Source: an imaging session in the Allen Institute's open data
# Visual cortex holds a motionless grating, down to the position of its stripes

A picture that never moves might be expected to fade from the visual cortex within a second or two. In this mouse it did not. Although some cells faded, a quarter of the neurons in a column of primary visual cortex (V1) stayed active while their preferred stripes stayed on the screen, and half of those grew more active as the seconds passed. The cells were so particular about where the stripes lay that the active group sometimes handed over to another with nothing changing on the screen, probably because the eye had moved. The mouse, still a beginner at its task, made almost no use of any of this.

## The circuit and the experiment

V1 receives the retinal image through the thalamus, mainly in its middle layer, and passes it to the layers above and below. Many of its neurons prefer edges of one orientation. Some, the simple cells, also need light and dark to fall in particular places. Complex cells accept their orientation at any position.

The mouse was a three-month-old male whose neurons, excitatory and inhibitory alike, could express a fast calcium indicator concentrated in the cell body (ribosome-tethered jGCaMP8s). Eight planes, each 400 µm wide and at nominal depths from 38 to 314 µm, were imaged 9.5 times a second for an hour. They held 2,904 neurons, most of them presumably excitatory. Activity is given as ΔF/F, the percentage rise in a cell's fluorescence above its baseline.

The animal was at the first stage of learning to lick for water when the picture changes. A stationary grating filled the screen and alternated between vertical and horizontal 322 times, with no blank in between. Licking too early postponed the change, and 22 changes came with free water. Each grating stayed for a median of 9 s, and for up to 41 s. The published protocol uses sharp-edged stripes that repeat every 25° of visual angle (Garrett et al., 2020, eLife).

Each orientation came in two versions, one turned 180° from the other, here called twins. The neural responses suggest that twins had their light and dark stripes exchanged, but the images themselves were not available to confirm this. The labels vertical and horizontal follow the usual convention for the recorded angles. Running and licking were measured. Pupil size and eye position were not available.

## Many cells hold the image, and half of those climb

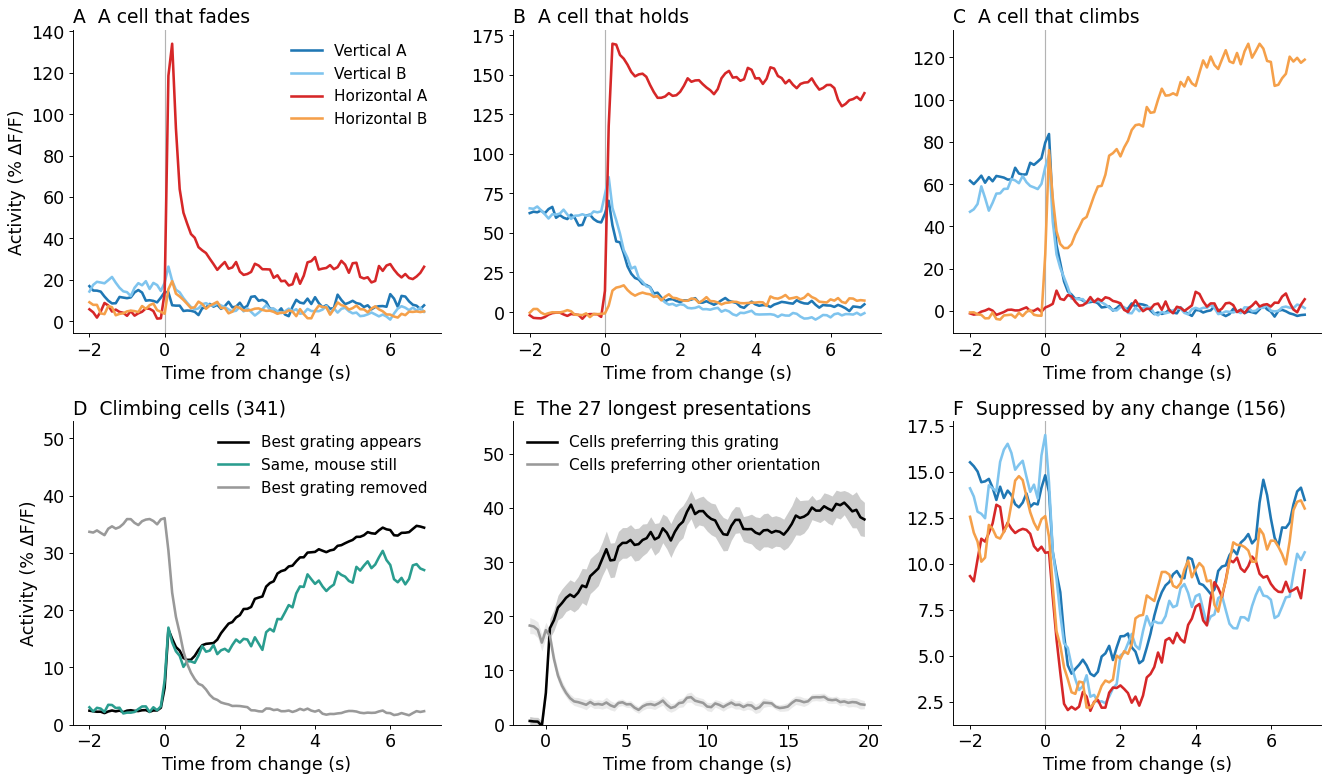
*Especially clear single cells (A–C) and groups of cells (D–F) around a change of grating. The groups were chosen on some trials and are shown on others, so their sizes differ from those in the text. In B and C, activity before a vertical grating is high because the cell's favourite horizontal grating often came just before.*

Averaged over all cells, V1 looked like a change detector. Mean activity rose from 6.6% to 10.4% in the half second after a switch and was back at its former level by about one second. Some 31% of cells gave a clear onset response to at least one grating.

That average hid an exchange of active cells. Five to six seconds after a switch, 717 cells (25%) were still reliably at least 10 percentage points more active for their best grating than for the other orientation. None passed this test when grating labels were shuffled. Of these sustained cells, 52% rose significantly between the first and the sixth second, and only 6% fell. The climbing cells gave a brief onset response, sagged, and then went from 14% to 33% on trials not used to pick them. They were halfway up at about 2.7 s.

Cells picked for late activity tend to be climbers. Among cells picked instead at one second, a third faded and only a sixth rose. Growth nevertheless won overall: across all cells, the differences between the four gratings were about a quarter larger at six seconds than at one. In the 27 presentations that outlasted 20 s, the sustained cells showed no decline, although the mouse was often moving or licking during these. One second of population activity, from any time after the first second, revealed the orientation in all 3,118 test seconds. It identified which of the four gratings was present in 96%, against 25% by chance.

A sluggish indicator is an unlikely cause of the climb, because the climbing cells lost half their signal within 0.3 s when their grating was removed, though calcium may exaggerate the rise in firing. Movement does not account for it either: with the mouse still and not licking, the cells climbed from 13% to 27%. The rise was in the cell bodies and nearly absent from the surrounding tissue.

Other work has found that during 10 s of a drifting grating, about as many V1 pyramidal cells gain strength as lose it, depending on the inhibition they receive from parvalbumin and somatostatin interneurons (Heintz et al., 2022, Nature Communications). Here a similar climb occurred without motion on the screen. A plausible mechanism is steady excitation set against inhibition that the switch recruits and that then wanes. Tiny eye movements may help to keep the excitation alive.

## A small group is suppressed whichever grating appears

If each switch brings a wave of inhibition, some cells should drop whichever grating appears. There were 197 such cells (7%), compared with at most one at arbitrary moments between changes. On separate trials, cells of this kind fell from 13% to 3%, lay lowest at about one second, and were half recovered at 3.3 s (panel F above).

The group's drop was similar for all four gratings. It persisted, at about two-thirds the size, when the mouse was still. It was absent on sham trials, in which the moment for a change passed with nothing happening. These cells made up 10% of the three deepest planes and 2.5% of the four shallowest.

Their recovery takes about as long as the climb of the sustained cells, and a fifth of them were themselves climbers, so one fading inhibitory signal could explain both. That is a guess: interneurons were not identified, and a temporary loss of excitation would look the same.

## Stripe position matters as much as orientation

A complex cell should treat twin gratings alike, and few sustained cells did. Among cells preferring horizontal stripes, the median response to the twin was 9% of the response to the favourite. Only 12% of them gave the twin even half as much. Across the population, the two horizontal gratings evoked patterns as different from each other as a horizontal and a vertical grating did.

The lasting activity therefore behaves like the output of simple cells. The likely mechanism is the classical one, in which a cell receives light-driven and dark-driven inputs from neighbouring patches of the visual field and is excited only when the stripes line up with them.

Cells preferring vertical stripes seemed less strict, giving the twin a median of 22%. The population also confused the vertical twins far more often, in 116 of 1,657 seconds compared with 6 of 1,461 for the horizontal twins.

## Under vertical stripes, activity travels around a ring

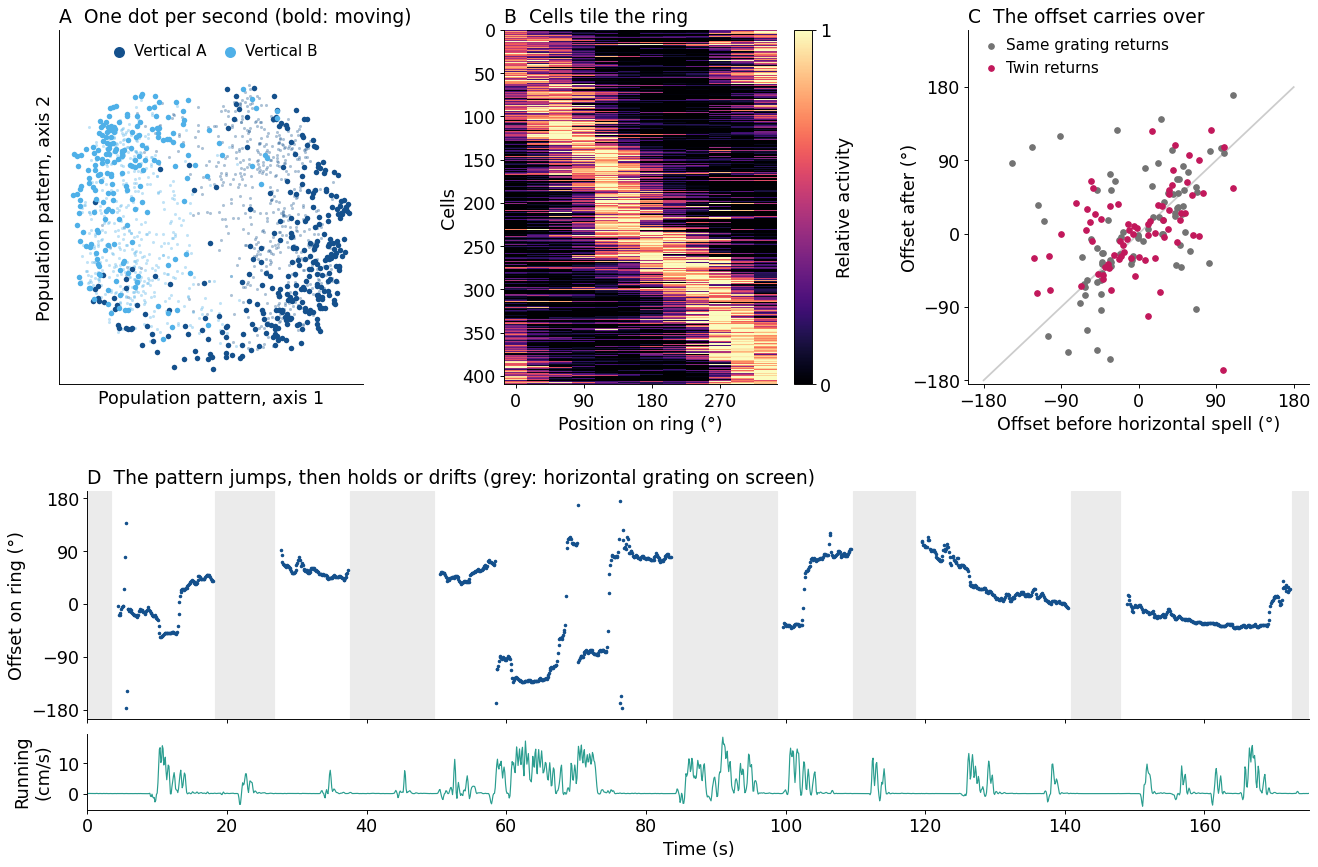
*A: population patterns during vertical gratings, with similar patterns placed close together regardless of overall strength. B: activity of 410 cells around the ring, with ring position taken from cells in other planes and the sorting taken from other trials. C, D: the offset is the distance around the ring from the usual position for the grating on the screen.*

Each horizontal grating kept to its own family of activity patterns. The two vertical gratings instead shared a continuous, closed ring of patterns. They usually occupied opposite sides, but the population wandered widely. During running it sat about 50° further round than at rest, in the same direction for both twins.

Individual cells tiled the ring. Among 410 strongly driven cells, the average cell was above half its peak over 114°, about a third of the circle, and was undriven on the far side. Cells in the two deepest planes and cells in the other six independently gave the same position, with a median disagreement of 7°. The whole column moved together.

While the screen stayed fixed, the pattern made 48 jumps of more than 60°, each typically complete in about half a second. Of these, 46 came within a second of a movement of the running wheel, although such periods filled only 49% of the time. Between jumps the pattern held or drifted slowly. For about 50 s in all it strayed so far that it resembled the absent twin (correlation about 0.4) more than the grating actually shown (about 0.1).

The simplest reading is that the ring represents the position of the stripes on the retina, and that the jumps are eye movements. Head-fixed mice make mainly horizontal saccades, averaging about 12°, when they try to turn the head (Meyer et al., 2020, Current Biology). Such a movement slides along horizontal stripes with little effect, but carries vertical stripes across the retina. If one lap equals one 25° stripe cycle, each cell responds over roughly 8° of displacement, and the typical jump implies a smallish saccade of 5–6°.

The reading predicts that an offset should survive a spell of horizontal stripes, since the eye can stay where it is. It should also apply to either twin when vertical stripes return. Both held. Offsets before and after a horizontal spell, typically 9 s long, correlated at 0.48 over 160 cases, against 0.12 for shuffled pairs from the same part of the session. When the other twin returned, the population reappeared on the opposite side of the ring with its offset preserved (0.50, or 0.77 in the 19 cases with almost no movement). A slip of the imaging plane would not readily produce this, because the offset passed from one set of cells to another.

One test was less supportive. During movement, abrupt changes of pattern of any kind also occurred under horizontal stripes, at 5.8 per minute compared with 8.5 under vertical stripes, and the difference was not significant. Vertical eye movements or shifts of arousal may contribute. The ring is a measurement, whereas its link to gaze is an inference.

## Middle depths respond first, and deeper cells hold more

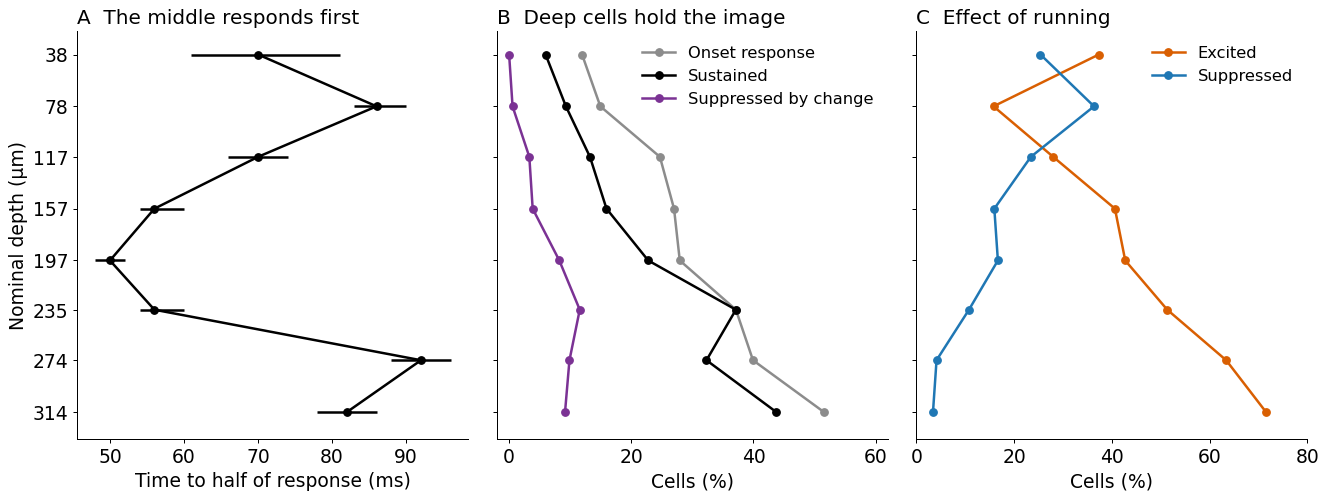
*Response timing (with 95% intervals) and the shares of different kinds of cell at each depth. The top plane held only 67 cells, and the others 295 to 493 each.*

Responding cells at 197 µm reached half their onset response 50 ms after the screen changed. Cells at 157 and 235 µm followed at 56 ms, those at 117 µm at 70 ms, and those at 78 µm at 86 ms. The two deepest planes were also late, at 92 and 82 ms. Such fine timing is measurable because changes fell at varying moments between imaging frames. Comparisons between planes depend on the recorded scanning order, but the planes at 235 and 117 µm were scanned simultaneously and still differed by 14 ms.

This sequence fits thalamic input arriving in the middle and spreading up and down. The leading zone is shallower than layer 4 is usually placed, and the deepest plane held larger, sparser cell bodies reminiscent of layer 5. The nominal depths may therefore understate how far down the column the planes lay. No layer marker was available.

Persistence followed a different gradient. Sustained cells made up 13% of neurons at 78–157 µm and 37% at 235–314 µm. This was not simply a matter of stronger signals at depth. Among cells with onset responses of similar size, the typical superficial cell kept just over a quarter of its response at six seconds, and the typical deep cell about 60%. Stronger adaptation or stronger suppression by large patterns in the upper layers could produce this gradient. Even so, the superficial cells together identified a grating more than four seconds old as well as the deep cells did (95% correct).

## Running strengthens the held image

The mouse ran for about a fifth of the hour. Running multiplied the sustained difference between a cell's best grating and the other orientation by about 1.8. Onset responses grew less, by a factor of 1.3. The gain was as large for horizontal stripes alone and appeared in both halves of the session, so neither sideways gaze shifts nor slow drift is a likely cause.

The effect ended quickly. Sustained cells averaged 44% during running, 25% one to four seconds after it stopped, and 24% during rest in general. Electrical recordings have shown that locomotion makes V1 responses less transient over the first second (Horrocks et al., 2024, Nature Communications). Here the boost extended to images that were already several seconds old.

Running did not excite every depth alike (panel C above). Overall it raised activity in 45% of cells and lowered it in 16%, where chance would flag under 1%. At 314 µm, 72% were excited and 3% suppressed. Only at 78 µm did suppressed cells outnumber excited ones, by 36% to 16%; the sparse top plane went the other way.

A stronger drive from the thalamus, together with added inhibition near the surface, could produce this pattern. The superficial dimming was typically under two percentage points, however, and changes in blood volume or focus could contribute to it. Without the pupil, running cannot be separated from the arousal that accompanies it.

## In stillness, a change promotes a rhythm

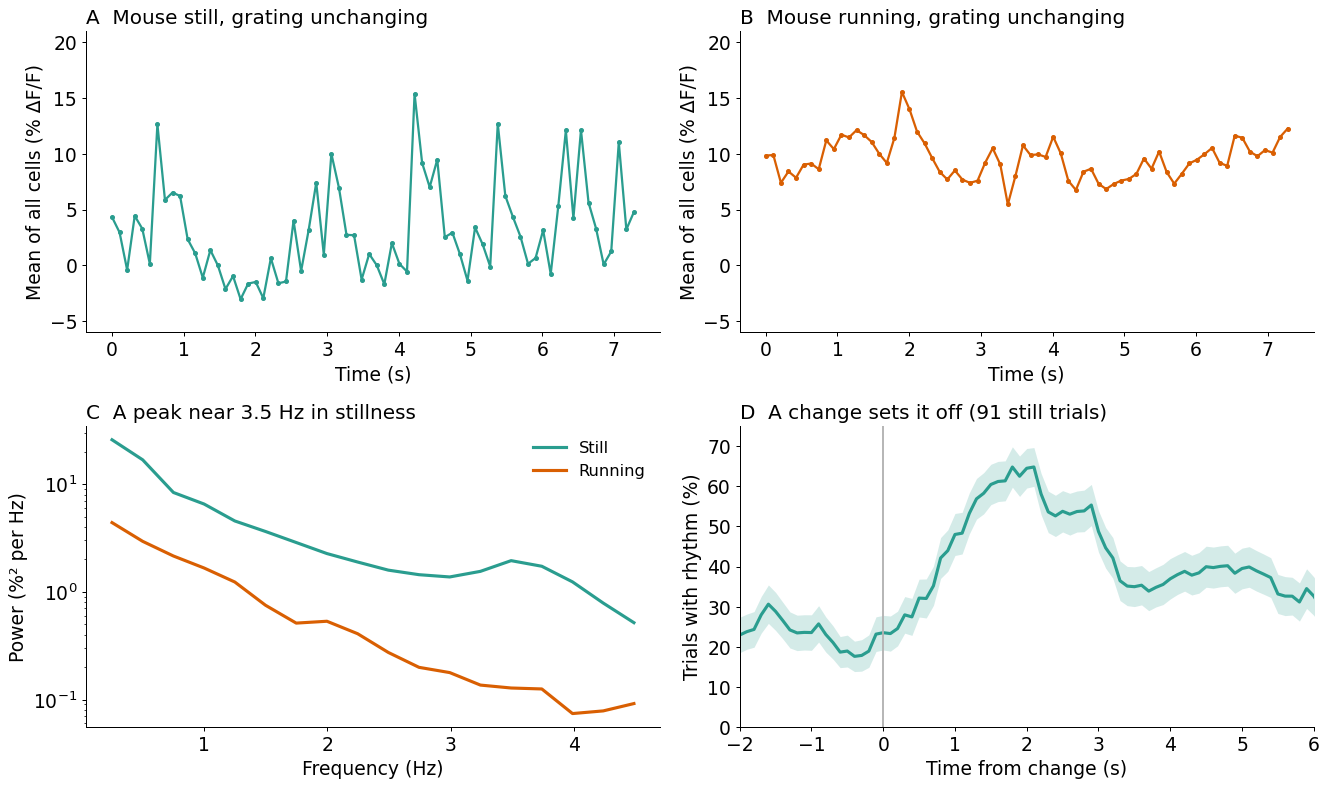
*Average activity of all cells during one of the longest rhythmic stretches (A) and during running (B). C: strength of fluctuations at each frequency. D: how often the rhythm was present around a change.*

When the mouse sat still, the column often broke into synchronous pulses at about 3.5 per second. Power near this frequency was ten times greater than during running, against about four times for slower fluctuations. Clear rhythm occupied about 30% of still time, or a fifth to a half under other definitions. All eight planes pulsed within about 20 ms of one another. The rhythm was present 26% of the time shortly before a change and 56% of the time two to three seconds afterwards.

Breathing can shake the brain at similar rates, but the pulses behaved like neural activity. Some 98% of cells brightened in step, whereas shaking should brighten some and dim others. The pulses were also nearly twice as large in a given cell when its preferred grating was on the screen.

During the rhythm, sustained cells averaged 19%, compared with 26% in other still periods. The held image was weaker, yet the grating remained just as identifiable (98% and 97% correct).

The rhythm probably corresponds to the 3–5 Hz oscillation known in mouse V1, which visual stimuli can trigger and which reduces responsiveness (Einstein et al., 2017, Journal of Neuroscience). That oscillation has been tied to the loop between thalamus and cortex (Nestvogel and McCormick, 2022, Neuron). It may also explain why climbing cells began their rise later when the mouse was still.

## The cortex registers the changes the mouse ignores

The mouse licked in time for 34 of the 300 changes that came without free water (11%). It also licked on 3 of 44 sham trials (7%), a rate statistically indistinguishable from that. In the last quarter of the hour it answered only 1% of changes.

V1 nevertheless signalled all 266 missed changes within about 0.3 s, and gave no such signal on any sham trial. On 93% of misses it also showed which twin had appeared, something its activity beforehand could only guess (46%). Its earliest response was not reliably larger on successes than on misses (a rise of 5.2 compared with 4.3 percentage points), although so few successes could hide a modest difference.

In this one beginner, on this one day, what limited performance probably lay beyond V1, in motivation or in the link from seeing to licking. Whether the climbing and holding cells are a standing feature of the circuit or are shaped by training would take later sessions to tell.

